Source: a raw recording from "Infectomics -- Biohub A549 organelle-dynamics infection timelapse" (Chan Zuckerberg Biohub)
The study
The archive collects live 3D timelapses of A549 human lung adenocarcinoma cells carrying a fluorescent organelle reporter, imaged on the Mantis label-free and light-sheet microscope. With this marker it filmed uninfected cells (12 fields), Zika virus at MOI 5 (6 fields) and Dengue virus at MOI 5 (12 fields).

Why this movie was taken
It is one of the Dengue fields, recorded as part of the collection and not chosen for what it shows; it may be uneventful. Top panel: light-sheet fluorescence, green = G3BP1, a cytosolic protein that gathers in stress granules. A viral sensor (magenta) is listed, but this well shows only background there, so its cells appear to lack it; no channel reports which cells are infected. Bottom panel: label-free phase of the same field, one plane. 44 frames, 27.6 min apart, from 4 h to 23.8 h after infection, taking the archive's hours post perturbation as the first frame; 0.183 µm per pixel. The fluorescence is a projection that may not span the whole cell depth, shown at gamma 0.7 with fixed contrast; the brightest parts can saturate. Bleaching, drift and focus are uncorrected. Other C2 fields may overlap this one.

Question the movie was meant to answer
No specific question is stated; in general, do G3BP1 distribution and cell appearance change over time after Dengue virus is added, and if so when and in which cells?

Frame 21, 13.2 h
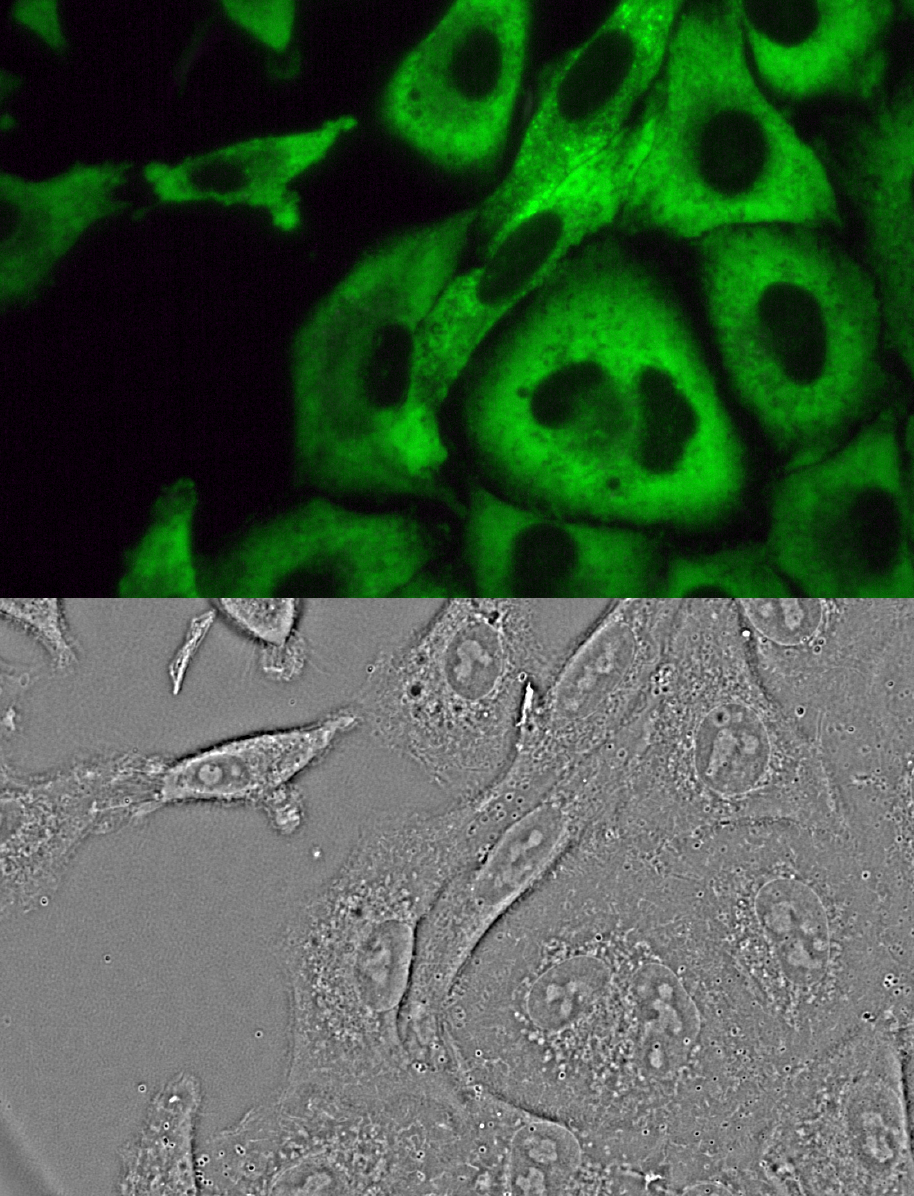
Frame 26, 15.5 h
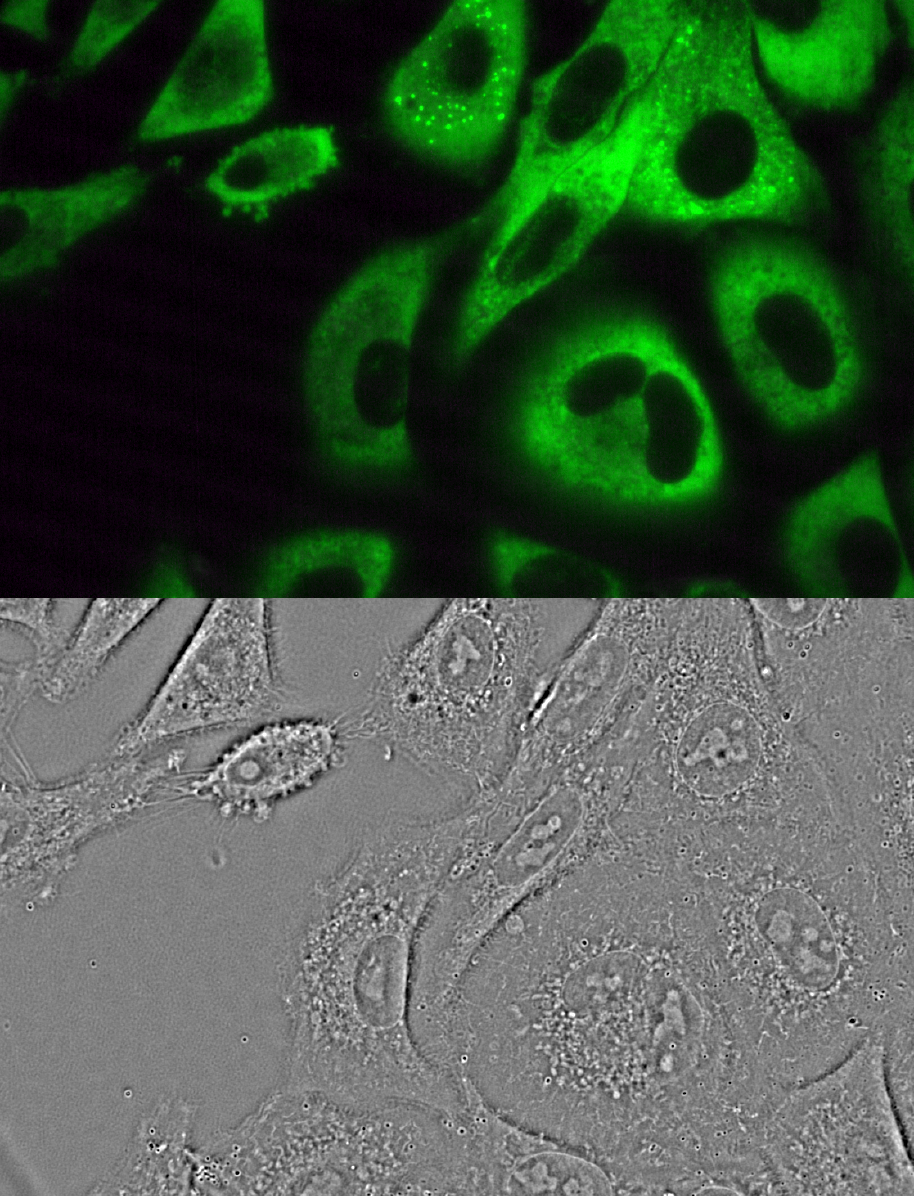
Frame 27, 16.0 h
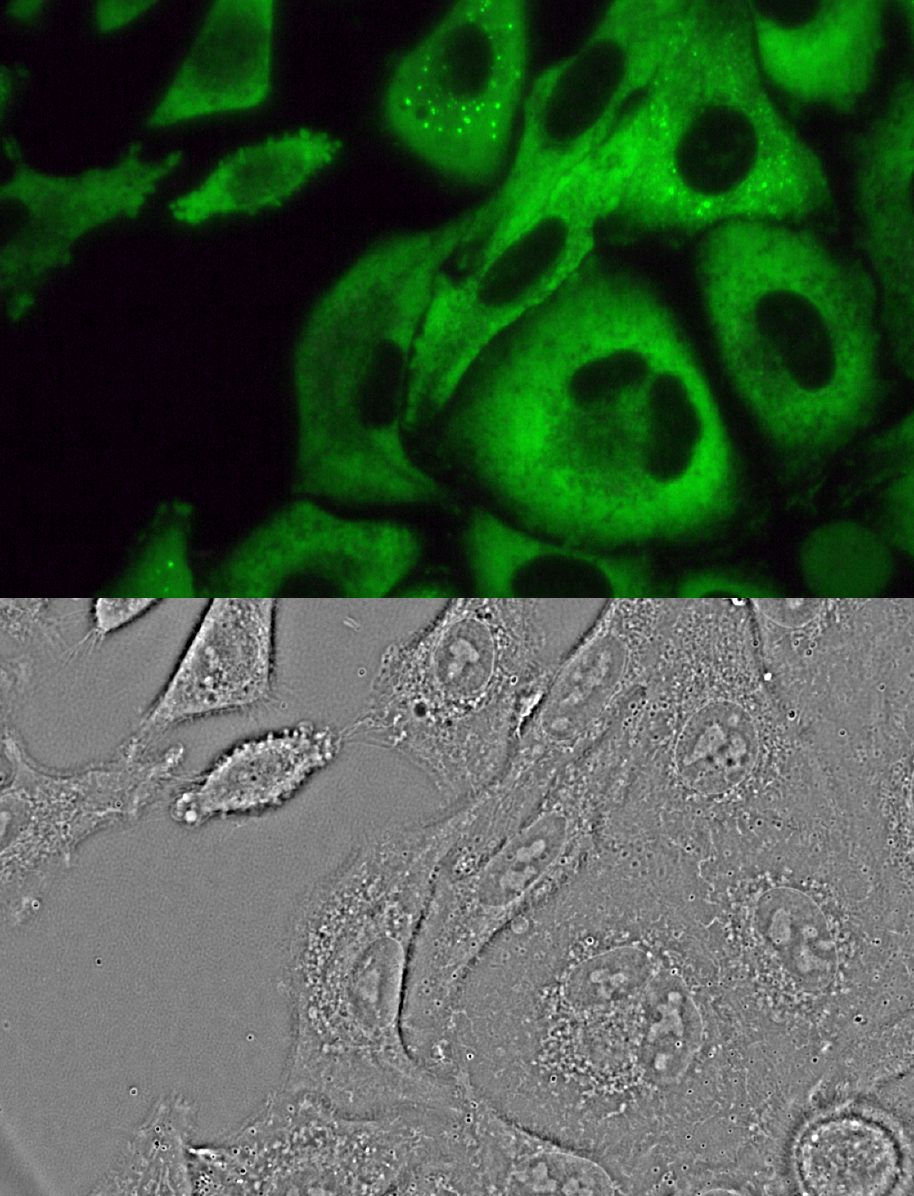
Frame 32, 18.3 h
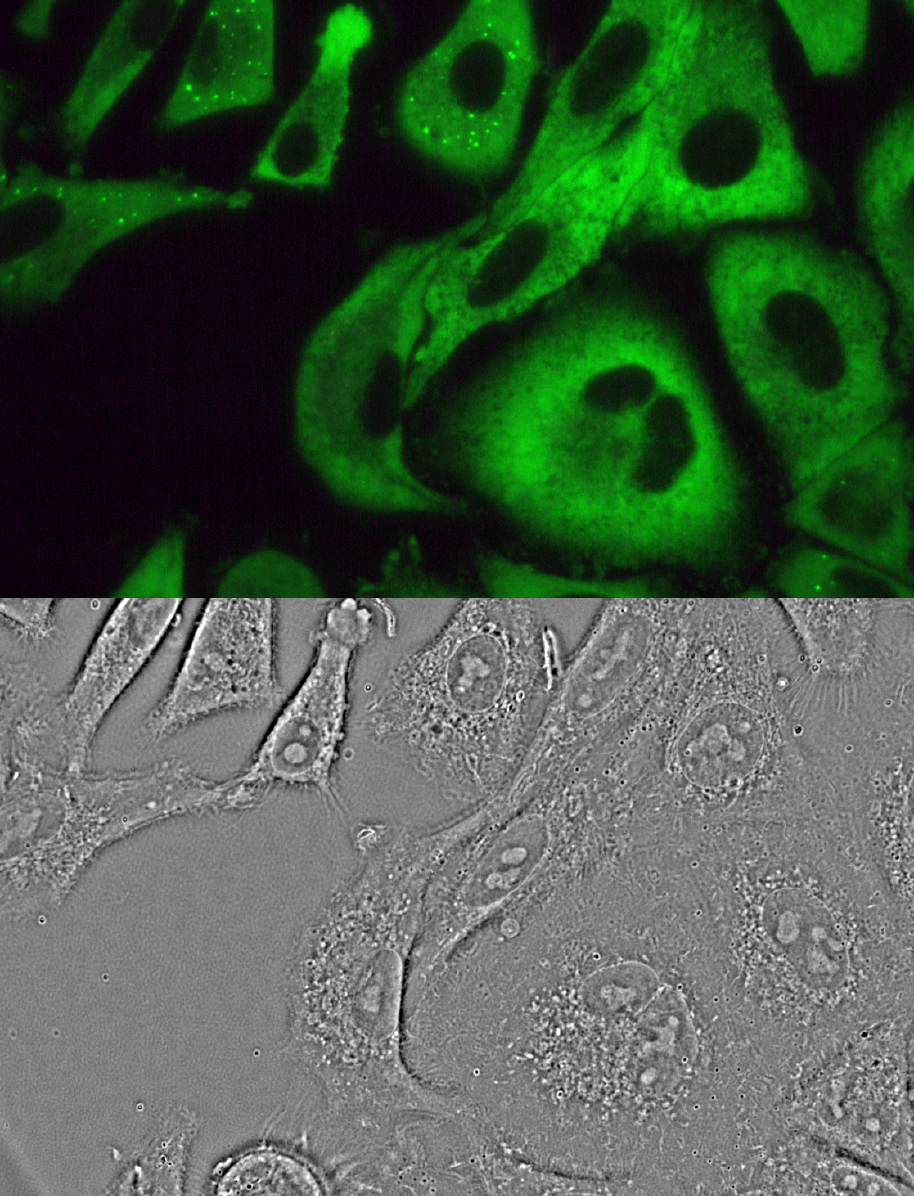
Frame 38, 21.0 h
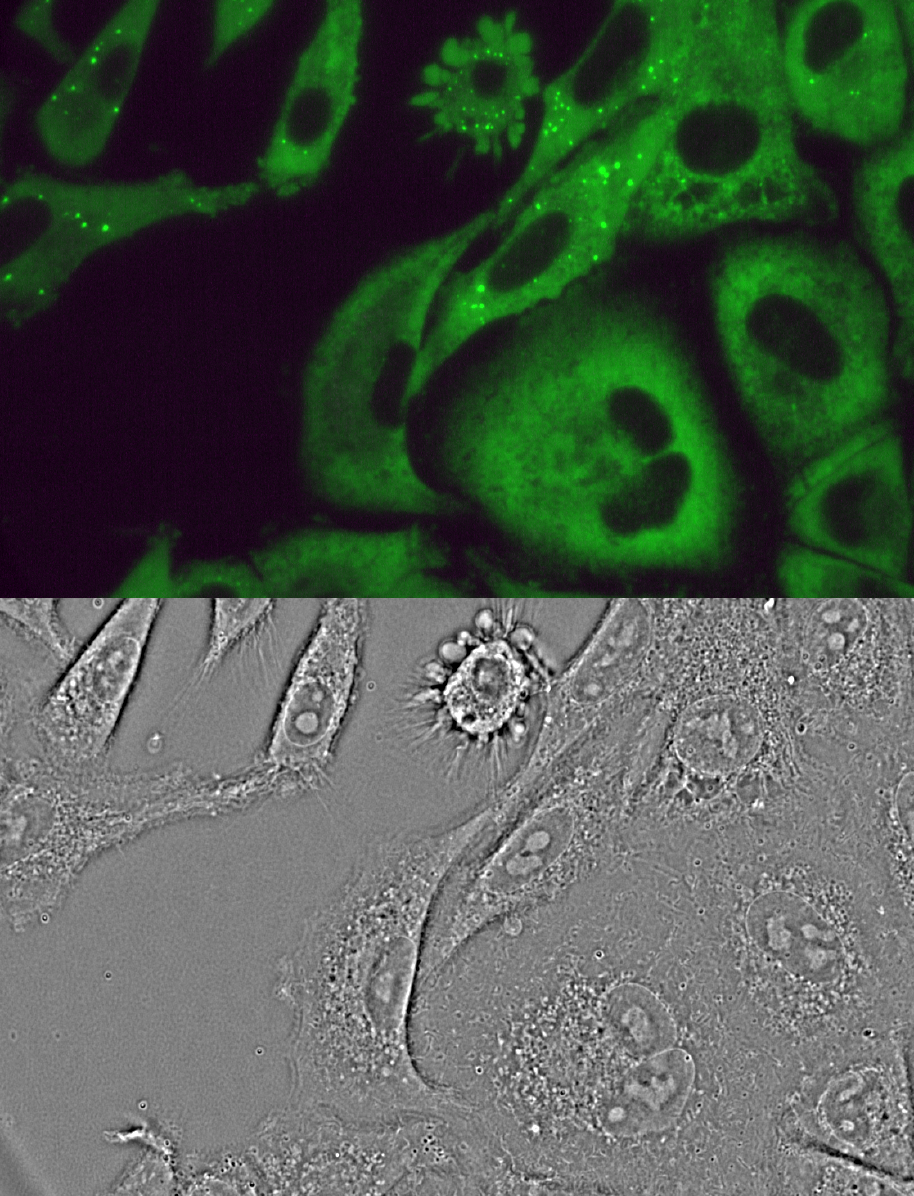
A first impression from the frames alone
Late divisions are followed by G3BP1 puncta; early divisions were not. Seen: the rounded cell at 16.0 h held even G3BP1. Its daughters carried a few bright puncta by 16.9 h, and these thinned by 18.3 h. A second cell, probably leaving mitosis at 18.7-19.2 h, carried puncta from 19.7 h. Daughters of the divisions at 4.5 and 6.8 h respread smooth. Known: PKR can be activated in mitosis, when nuclear double-stranded RNA meets cytosol. Inference: mitotic exit may push a cell already loaded with viral RNA over its threshold for translational arrest, so cell-cycle timing could explain part of the staggered onset. Only two late cases are clear, and granules were becoming commoner anyway.

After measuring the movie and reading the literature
Granules after late divisions in one dengue well
In one dengue-exposed well, 10 of 13 newborn cells from late divisions gained small dots of the stress-granule protein G3BP1 within about two hours, against 16 of 43 initially smooth neighbours that did not divide, but 4 of 4 newborn cells followed as long in another dengue well did not.

Dengue-exposed A549 cells gather G3BP1 into puncta from the middle of this movie, and the first reader noticed that two late-dividing cells did so soon after mitosis. The central case is real: a cell evenly filled at 16.0 h gives two daughters that both carry sharp puncta at 16.9 h, nearly gone by 18.7 h. The second cell rounded at 18.7 h and has lasting puncta from 19.6 h, but its sister is out of view and its counts barely pass threshold. Daughters of the 4.5 h division stay smooth; I could not verify a 6.8 h division.

The strongest evidence speaks against a general effect. In an independent dengue well, 0 of 6 daughters of divisions after 13 h gained puncta within about an hour, and 0 of 4 within 1.8 h. One pair with nuclear sensor signal looked smooth to 23 h. Mitosis in a sensor-positive cell is therefore not sufficient, though those cells carry an extra construct.

Within well C2 the pattern is suggestive. Over seven late divisions in two fields, 10 of 13 daughters crossed threshold within about two hours, against 16 of 43 initially smooth non-dividers (p=0.024), or 9 of 39 with a looser detector (p=0.0009). A shorter window, examined first, gave only 5 of 13 against 10 of 68. The p values ignore that sisters and shared neighbours are not independent, and positions were set by hand and unblinded. Both sisters passed in three of six pairs.

Controls limit but do not erase the signal. In the short window 0 of 19 uninfected, 0 of 13 Zika and 0 of 16 earlier dengue daughters passed. In the longer window 2 of 14 daughters from uninfected, Zika and C4 divisions passed, both Zika at the strict threshold, so the threshold lies near noise. Late daughters are also dim and thin, which favours detection, and a projection that misses part of a thick mother could make onset look later than it was. It could not by itself create puncta that persist over several frames.

The best reading is a possible, modest post-mitotic excess in this well, on top of a rise that non-dividing cells share. What is seen is puncta and their timing. That they are stress granules, that these particular cells are infected, and that PKR or nuclear double-stranded RNA is involved are all untested.

No paper accompanies the record. The nearest paper opened, a review, states that dengue induces delayed granules and that granules oscillate in HCV infection; a link to division is what would be new. A blinded, anaphase-aligned count over all twelve dengue fields is the deciding test.

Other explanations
1. COINCIDENCE WITH A RISING BACKGROUND (about 40%). For: 16 of 43 (strict) or 9 of 39 (loose) smooth non-dividers switched on in the same windows; a non-dividing neighbour of D4 gained spots alongside that division at 13.2-14.1 h; D8 and one D9 daughter only passed after about 1.5-2 h. Against: 10 of 13 in daughters.
2. DETECTION BIAS (likely part-contributor). Late daughters are dimmer, thinner and less crowded, which lowers the bar for a relative-contrast detector; thick or rounded mothers may hide puncta in a partial projection. Against: uninfected daughters 0 of 19 short, 0 of 6 long at the strict threshold; M5 and D7 puncta are plain by eye.
3. VIRUS-INDEPENDENT reappearance of bodies dissolved in mitosis (about 5%). Background knowledge, not retrieved here. Against: uninfected daughters stay clean; M5 had no visible puncta to restore.
4. MITOTIC PKR ACTIVATION adding to viral RNA (the reader's mechanism; about 10%). Nothing here measures it; E6 shows that sensor-positive cells can divide without puncta.
5. DRIFT, BLEACHING OR FOCUS as the whole cause: unlikely (a check and multi-frame persistence).

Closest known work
PMC11962251 (review; opened, passages read) is the nearest opened paper. It states that dengue induces delayed stress-granule formation, citing Xia et al. 2015, 'Dengue virus infection induces formation of G3BP1 granules in human lung epithelial cells' (not opened, no PMC id shown). It also describes oscillating stress-granule assembly and disassembly with PKR-dependent phosphorylation in HCV-infected cells (Ruggieri et al. 2012, PMC3873964, not opened). Same: dengue, lung epithelial cells, G3BP1 granules, transience. Left as new: only a possible link to recent division, which the passages read do not mention.
Abstracts only, not opened: PMC9388085, double-stranded RNA drives PKR foci and translational arrest, no mitosis; PMC6613768, Zika disrupts arsenite-induced granules; PMC8857493, flaviviruses recruit VCP to disassemble granules; PMC7599166, translation of most mRNAs is repressed in mitosis, no virus.
Mitotic PKR activation is the first reader's recalled lead; searches did not return the primary paper.

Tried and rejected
The first spot detector gave about 100 false spots per uninfected frame and was dropped; its first run returned nothing. An edge-resistant ring test replaced it, checked by overlay. A 40 px, two-frame count at hand positions gave 5 of 13 late C2 daughters against 10 of 68 smooth neighbours; a 45 px, four-frame count following the nearest nucleus gave 10 of 13 against 16 of 43. Both are reported; the second was chosen after the first. Blebbing cells (V1) and divisions at the edge (V7, Z7) were left out. D2 and D3 were not counted as positive: in D2 puncta came about 2.8 h after division with uncertain identity; D3 daughters stayed smooth for over 1 h. Searches for granules linked to division returned no match, which is a limited search.

